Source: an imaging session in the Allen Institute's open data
# A motor cortex neuron bursts as the port it drives comes near

In this session one neuron in the motor cortex of a mouse was wired to a water port. When the cell brightened, the port moved toward the mouth. The mouse earned water on 68 of 88 trials, which looks like good control of a single cell.

Yet the cell was about six times likelier to burst once the port was already close, and its three largest bursts followed failed trials that left the port stranded within about 2 mm of its goal. Influence seems to have run in both directions: the cell moved the port, and a nearby port recruited the cell. The pattern was there in the first quarter of the session, and performance did not improve in 21 minutes.

## The circuit and the task

The cells lie 125 µm deep in primary motor cortex, in the upper part of layer 2/3, in a six-month-old male mouse whose excitatory neurons carry the slow calcium indicator GCaMP6s. Neurons in this layer combine sensory and other cortical input, excite one another and feed the deeper output layers. Twenty-five cells, picked by the experimenter, were followed at 19 frames per second through five minutes of rest and then through the task. Activity is given as ΔF/F, the percentage rise in fluorescence over a cell's baseline.

Each trial began with the port withdrawing and a tone sounding. Whenever the chosen neuron, the conditioned cell, rose more than about 30% above baseline, the port stepped forward, faster for a brighter signal. Nine steps of 0.68 mm within ten seconds made a hit, and a lick then released water. Otherwise the trial was a miss and the port stayed where it had stopped. The next trial waited until the cell was quiet.

Other work with this task found that mice typically improve within tens of trials, and that the conditioned cell increases its activity more than its neighbours do (Daie and colleagues, 2026, preprint). In that study a pole on the port let the mice feel its approach with their whiskers. The mouse here had already performed 22 trials that day without saved imaging, and how long it had trained is not known.

## 1. The port creeps in, and a burst finishes the job

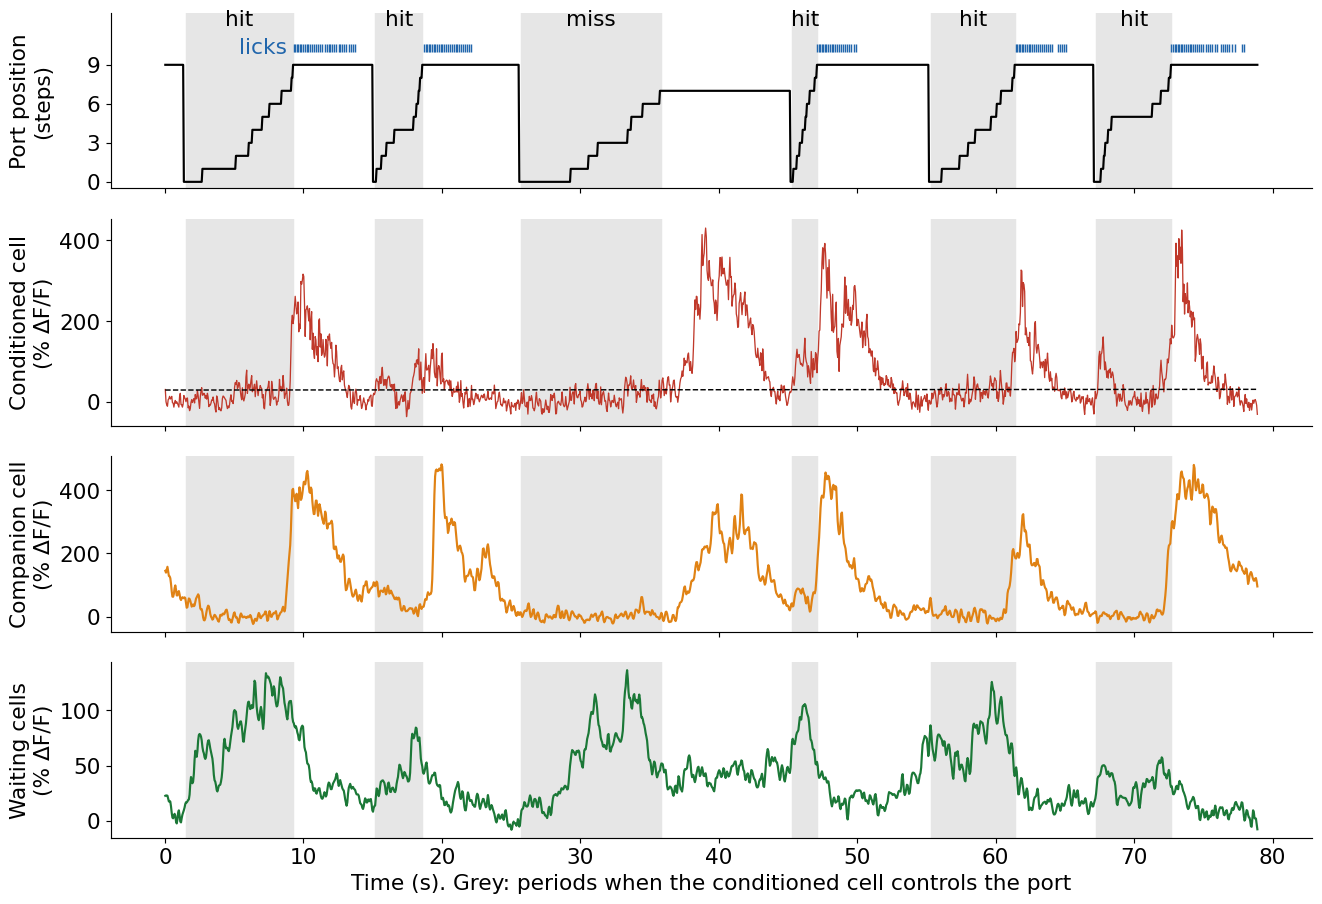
The figure shows six consecutive trials, with the conditioned cell's threshold as a dashed line. The two lower traces belong to neighbours introduced below. For much of a trial the conditioned cell hovered near threshold and the port advanced in isolated steps. Of the first six steps of a trial, 54% were taken while the cell's typical level over the surrounding second was below threshold. Only 3% of the last two steps were. On hits, the median gap between steps shrank from 0.96 s at the start to 0.20 s at the end, and the port arrived after a median of 5.6 s.

The burst reached a median of 226% ΔF/F and peaked 0.5 s after arrival. Only 11% of the cell's above-threshold signal fell in the periods when it could move the port, which filled 47% of the session. Half came after arrival, and 39% after misses, mostly after just three of them.

This pattern comes largely from the task's rule and does not show poor timing by the cell. A typical burst can cover all nine steps in about 0.6 s, so it ends the trial, and the next trial waits for its slow glow to fade. Played backwards through the same rule, the cell's trace gave the same creep and a share of 9%. Its neighbours, scaled to the same brightness, gave 7 to 16%.

The creep probably arises because the threshold sat only about 2.4 standard deviations of frame-to-frame noise above baseline, so a small rise in activity let brief flickers cross it. Noise alone was not enough: simulated noise at baseline never brought the port in. Small fluctuations in the cell tracked the signal shared across the field (correlation 0.4 to 0.5), so surrounding axons and dendrites may have supplied some of the early push.

## 2. A nearby port predicts a burst

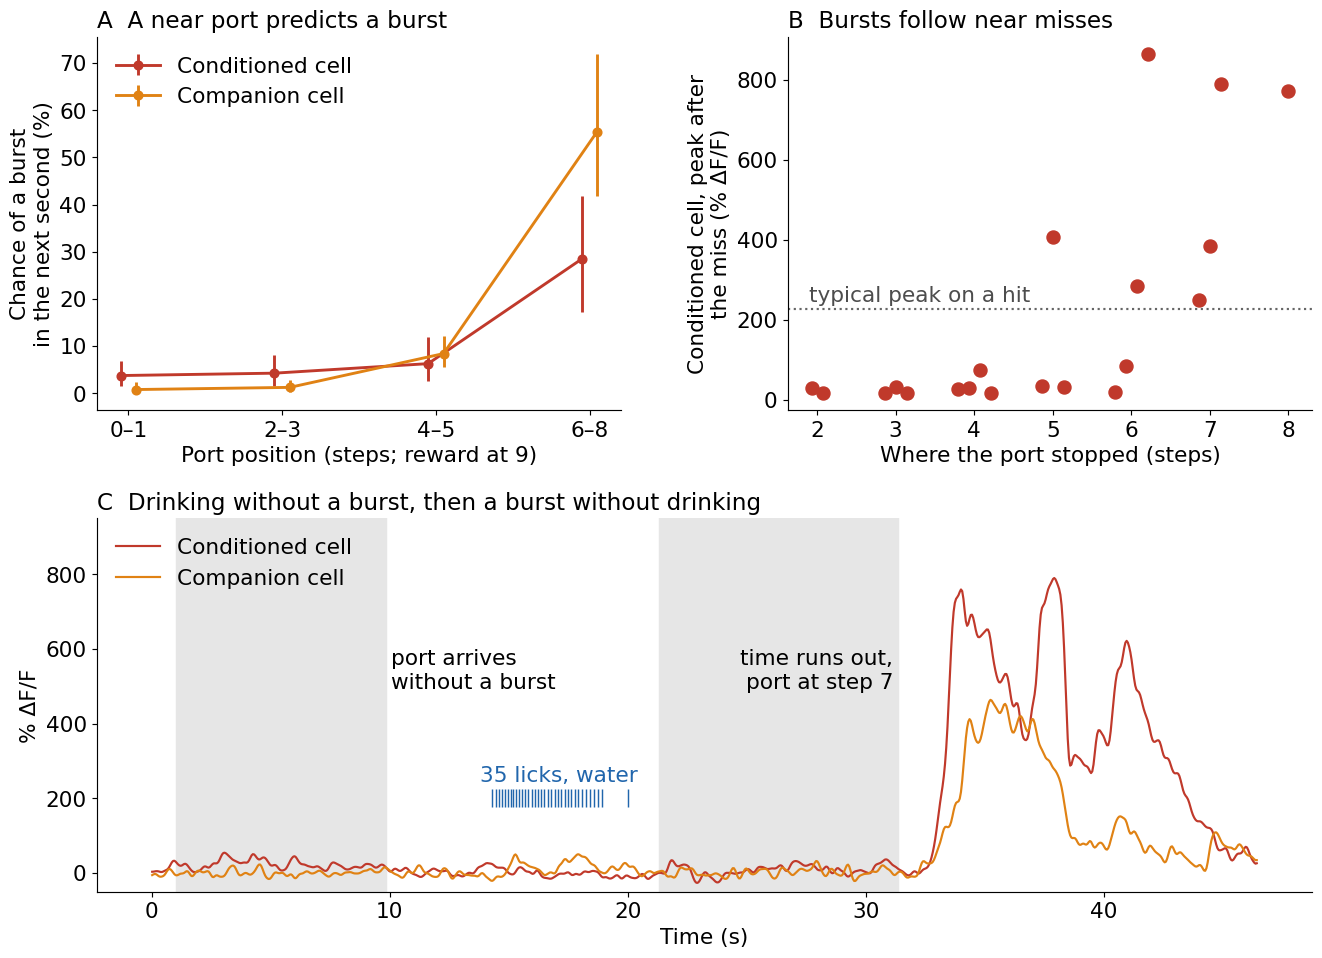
A cell that drives a port will always look active just before the port arrives. The more telling question is what a quiet cell does next. Leaving aside the first 1.5 s of each trial, a quiet conditioned cell had a 4.5% chance of exceeding about 75% ΔF/F in the next second if the port had taken five steps or fewer. With the port at steps six to eight, within about 2 mm of its goal, the chance was 28% (panel A; bars are 95% intervals).

Elapsed time does not explain this. With time in the trial and the cell's recent brightness held constant, each step multiplied the odds of a burst by 1.7 (95% interval 1.4 to 2.3). Nor does the task's rule, since the backward trace and the neighbours gave only 0.8 to 1.3. At a given position, bursts actually became less likely as the trial wore on. The effect appeared in both halves of the session.

A second neuron, here called the companion cell, had no link to the port and showed the same dependence more sharply. Its chance of bursting rose from about 1% over the first three steps to 55% at steps six to eight.

The likely mechanism is positive feedback that runs through the outside world. Weak activity brings the port closer, the mouse senses it and responds, and that response excites the cell that pulls the port the rest of the way. Touch is a plausible trigger. Port position was never set independently of the cell, however, so a slow internal build-up that advances the port and also ends in a burst remains possible.

## 3. The largest bursts follow near misses

The 20 misses offer a partial test, because the port then stood still at varying distances and the cell could no longer move it (panel B). Bursts above 200% ΔF/F followed none of the nine misses that ended at two to four steps. They followed three of the seven that ended at five or six, and all four that ended at seven or eight.

Activity in the four seconds after the time-out rose with the port's final position (rank correlation 0.68, p = 0.001). The relation survived allowing for the cell's earlier activity and for the trial's place in the session (0.54, p = 0.03). The companion cell followed the same rule (0.73).

The bursts began 0.2 to 3.9 s after the time-out. The three largest reached 770 to 870% ΔF/F, above the 614% of the strongest hit. They also had a cost, because the next trial could not start until the cell settled. The pause after these seven misses lasted a median of 12.2 s, against 4.8 s after the others, and once stretched to 33 s.

A general signal of failure should have followed distant misses too, and no tone marked the time-out. A better guess is that the mouse kept trying to get at a port that was almost within reach, and that nothing ended the attempt because no water came.

## 4. A small ensemble fires just before the first lick, but drinking does not require it

Four other cells peaked with the conditioned cell around arrival. The companion was the most striking. It exceeded 100% ΔF/F only two or three times in five minutes of rest, yet did so on 67 of 68 hits, with a median peak near 440%. Its correlation with the conditioned cell was 0.00 at rest, when it was nearly silent, and 0.50 in the task. For another member the correlation went from 0.09 to 0.65. The task probably supplied a common input that rest did not.

The approach to the first lick had a consistent order on average. Several cells outside the ensemble rose first, reaching half their rise 1 to 2 s before the tongue touched the port. The conditioned and companion cells reached half their rise 0.2 s before contact. Since the indicator lags spikes, firing began earlier still. The mouse was evidently ready: on half the hits its tongue touched the port even before the port had formally arrived.

One trial separates the ensemble from licking itself (panel C above). The port crept all the way in without a burst, and the mouse did not lick it for 4.5 s, whereas on 95% of hits it licked within 0.15 s. Just after one further step of the port, it drank with 35 licks while the conditioned cell stayed below 30% and the companion reached only about 50%. One other ensemble member did respond. The very next trial was a near miss, and both cells burst with no lick contact and no water. Six of the seven bursts after misses had no contact at all.

So neither water nor tongue contact is needed for the burst, and on this single trial neither drinking nor a close port was enough to cause it. The two cells may accompany an active attempt to get at the port, such as straining, reaching or licking at the air. Only licks that touched the port were measured, so the movement is a guess.

## 5. Most cells switch off as the mouse gets its water

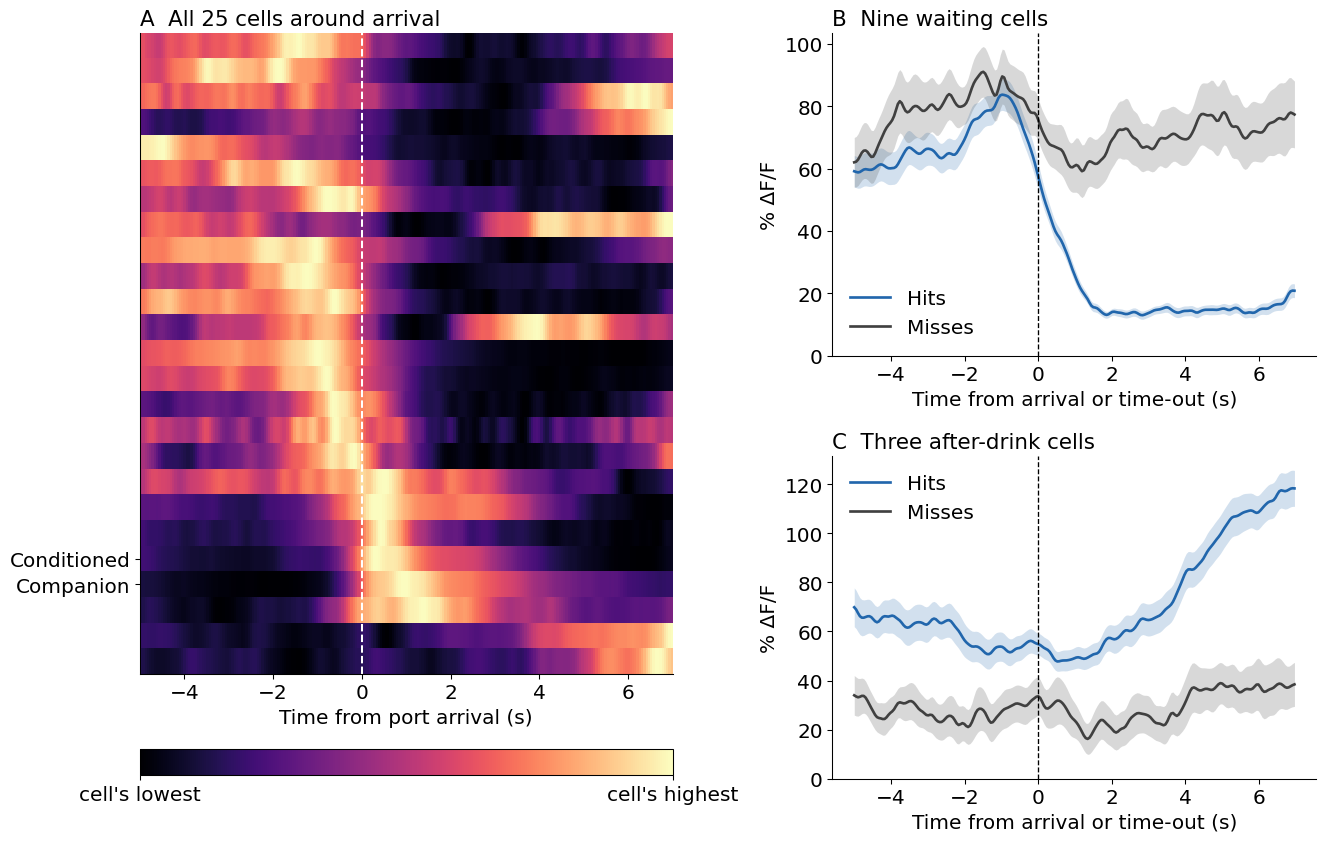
The ensemble was a minority. Seventeen of the 25 cells were less active 1 to 3 s after reward than in the two seconds before it, and only five were more active, each judged against time-shifted versions of its own trace. Panel A shows this handover, with cells ordered on one half of the hits and displayed on the other.

Nine of the cells that switched off also stayed relatively active between trials after a miss. These waiting cells averaged 76% ΔF/F just before arrival and 14% two to four seconds after reward, and their joint signal fell on all 68 hits (panel B). After misses it changed on average only from 85% to 70%. During drinking they were well below their resting average of 45%. Their definition builds in the direction of these differences, so the size and timing are what is informative.

The decline began about 0.8 s before the first lick, too early to be caused by water. On the trial with the delayed lick, the waiting cells had already dropped from 107% to 35% before drinking began. They also halved, from 103% to 49%, during the seven large bursts after misses, but on average did not fall after the other 13 misses. They seem to stop at about the moment the ensemble starts, with or without water.

The ensemble might silence them through local inhibitory neurons, which were not visible here. But they also fell on the one hit that had no burst, so both groups may instead follow a change in what the animal is doing.

## 6. The last outcome lingers but does not predict the next

Three cells did the opposite of the waiting cells and climbed as the lick bout, about four seconds long, came to an end (panel C). Just before the next trial they stood at 101% ΔF/F after a hit and 28% after a miss. The waiting cells stood at 14% and 78%. The gap before time zero in panel C probably arises because quick hits still carry activity from the start of the trial; slow hits and misses did not differ at matched times.

In all, 17 cells distinguished the previous outcome in the second before a new trial. Together, the conditioned cell's 24 neighbours identified that outcome on 81 of 87 held-out trials, where always guessing a hit would score 67. The difference was still readable two to three seconds into the new trial and had gone by four to five.

It had no detectable consequence, although 20 misses could hide a modest one. The same activity did not predict the coming outcome, and the mouse succeeded on 79% of trials after a hit and 75% after a miss.

Other work has found traces of the previous outcome in mouse motor cortex (Levy and colleagues, 2020), and activity in this task that persists from reward until the next trial (Daie and colleagues). The pattern here need not be a stored memory. After a hit the mouse had just drunk and the port was at its mouth, so posture, touch and slowly fading calcium could all carry the difference.

## 7. The late burst persists while an early response fades across the field

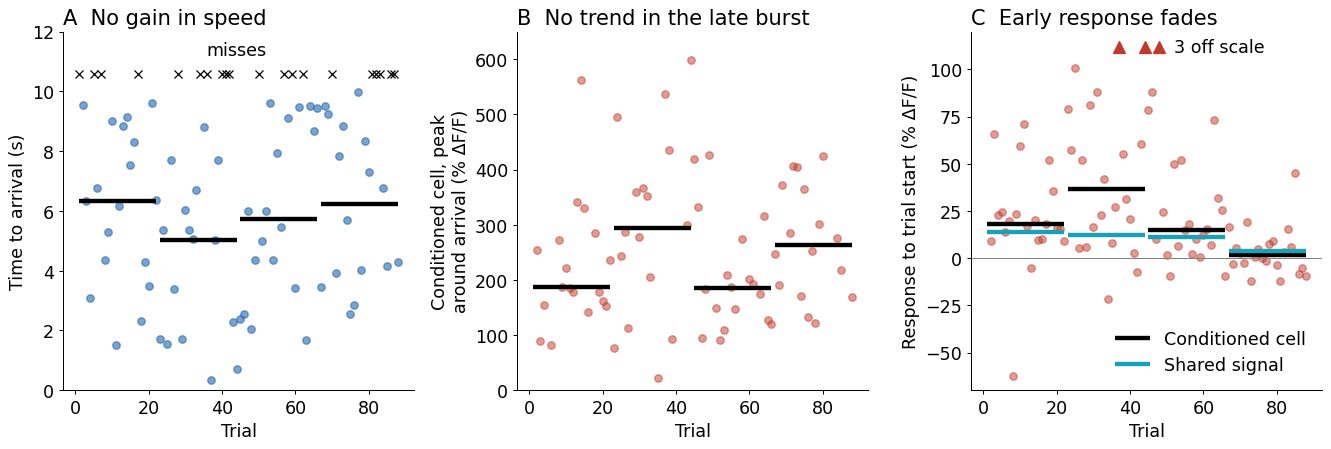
Performance did not improve. The mouse hit on 7 of its first 10 trials, and on 18, 16, 18 and 16 of 22 in successive quarters. Time to arrival showed no trend (panel A; bars are medians), and nor did the peak of the conditioned cell's burst (panel B).

The task did engage the cell. Its mean activity was 58% ΔF/F, against 17% at rest, and its resting trace replayed through the port's rule would have succeeded in only about a third of ten-second windows. Its task trace succeeded in 72% of windows started at arbitrary times, close to the real 77%, but that trace already contains the bursts that came with each approach of the port.

What changed was the cell's brief response to the start of a trial (panel C). Its median was 18%, 37%, 15% and finally 2% ΔF/F across the quarters (rank correlation with trial number −0.40). The early rise was not statistically reliable, but the later loss was. This response gave the port a head start, worth an average of 3.6 steps in the first 1.5 s during the second quarter and only 0.8 during the last, yet the mouse hit equally often in both.

The loss was widespread. The signal shared across the field, estimated from the least active cells, rose by 14% at trial start in the first quarter and by 4% in the last. Of the 24 neighbours, 21 responded less in the last quarter than earlier, although the ten strongest together kept most of their response. Much of the conditioned cell's early response may therefore be light from surrounding tissue, but a weaker decline remained with the shared signal subtracted (−0.30). Loss of focus or bleaching is unlikely, since its baseline and late burst held up. One guess is that the tone and the withdrawing port roused the mouse less as it habituated or grew sated.

## How far the evidence goes

These are 25 selected cells in one session from one mouse. Their signals include some light from surrounding tissue, and the brain moved by a few micrometres. Measured motion explained a median of 4% of a cell's variance and at most 7% for the conditioned cell, but up to a third for one of the cells that climbed after drinking. It was sampled too slowly to catch quick jolts. The shared signal rose by less than 10 percentage points at arrival while the conditioned cell rose by about 150, and neighbouring cells moved in opposite directions. The large effects therefore very probably belong to the cells.

Body movement and arousal were not measured and could underlie any of the groups. The protocol also scheduled about 2.4 s of blue light after every trial, and the traces dipped by 1 to 3% at its onset. An unnamed virus had been injected, but the records name no light-sensitive protein. If the light was on, it could have signalled the end of a miss or altered activity between trials.

The session suggests that a high success rate in a brain-computer interface can come from a neuron's existing place in behaviour, whether or not earlier training put it there. A cell that fires when the animal goes for a nearby port will finish the job once the port has crept close enough, which may leave little pressure to learn anything else. Moving the port to chosen distances with the cell disconnected, while filming the face and paws, would test that account.

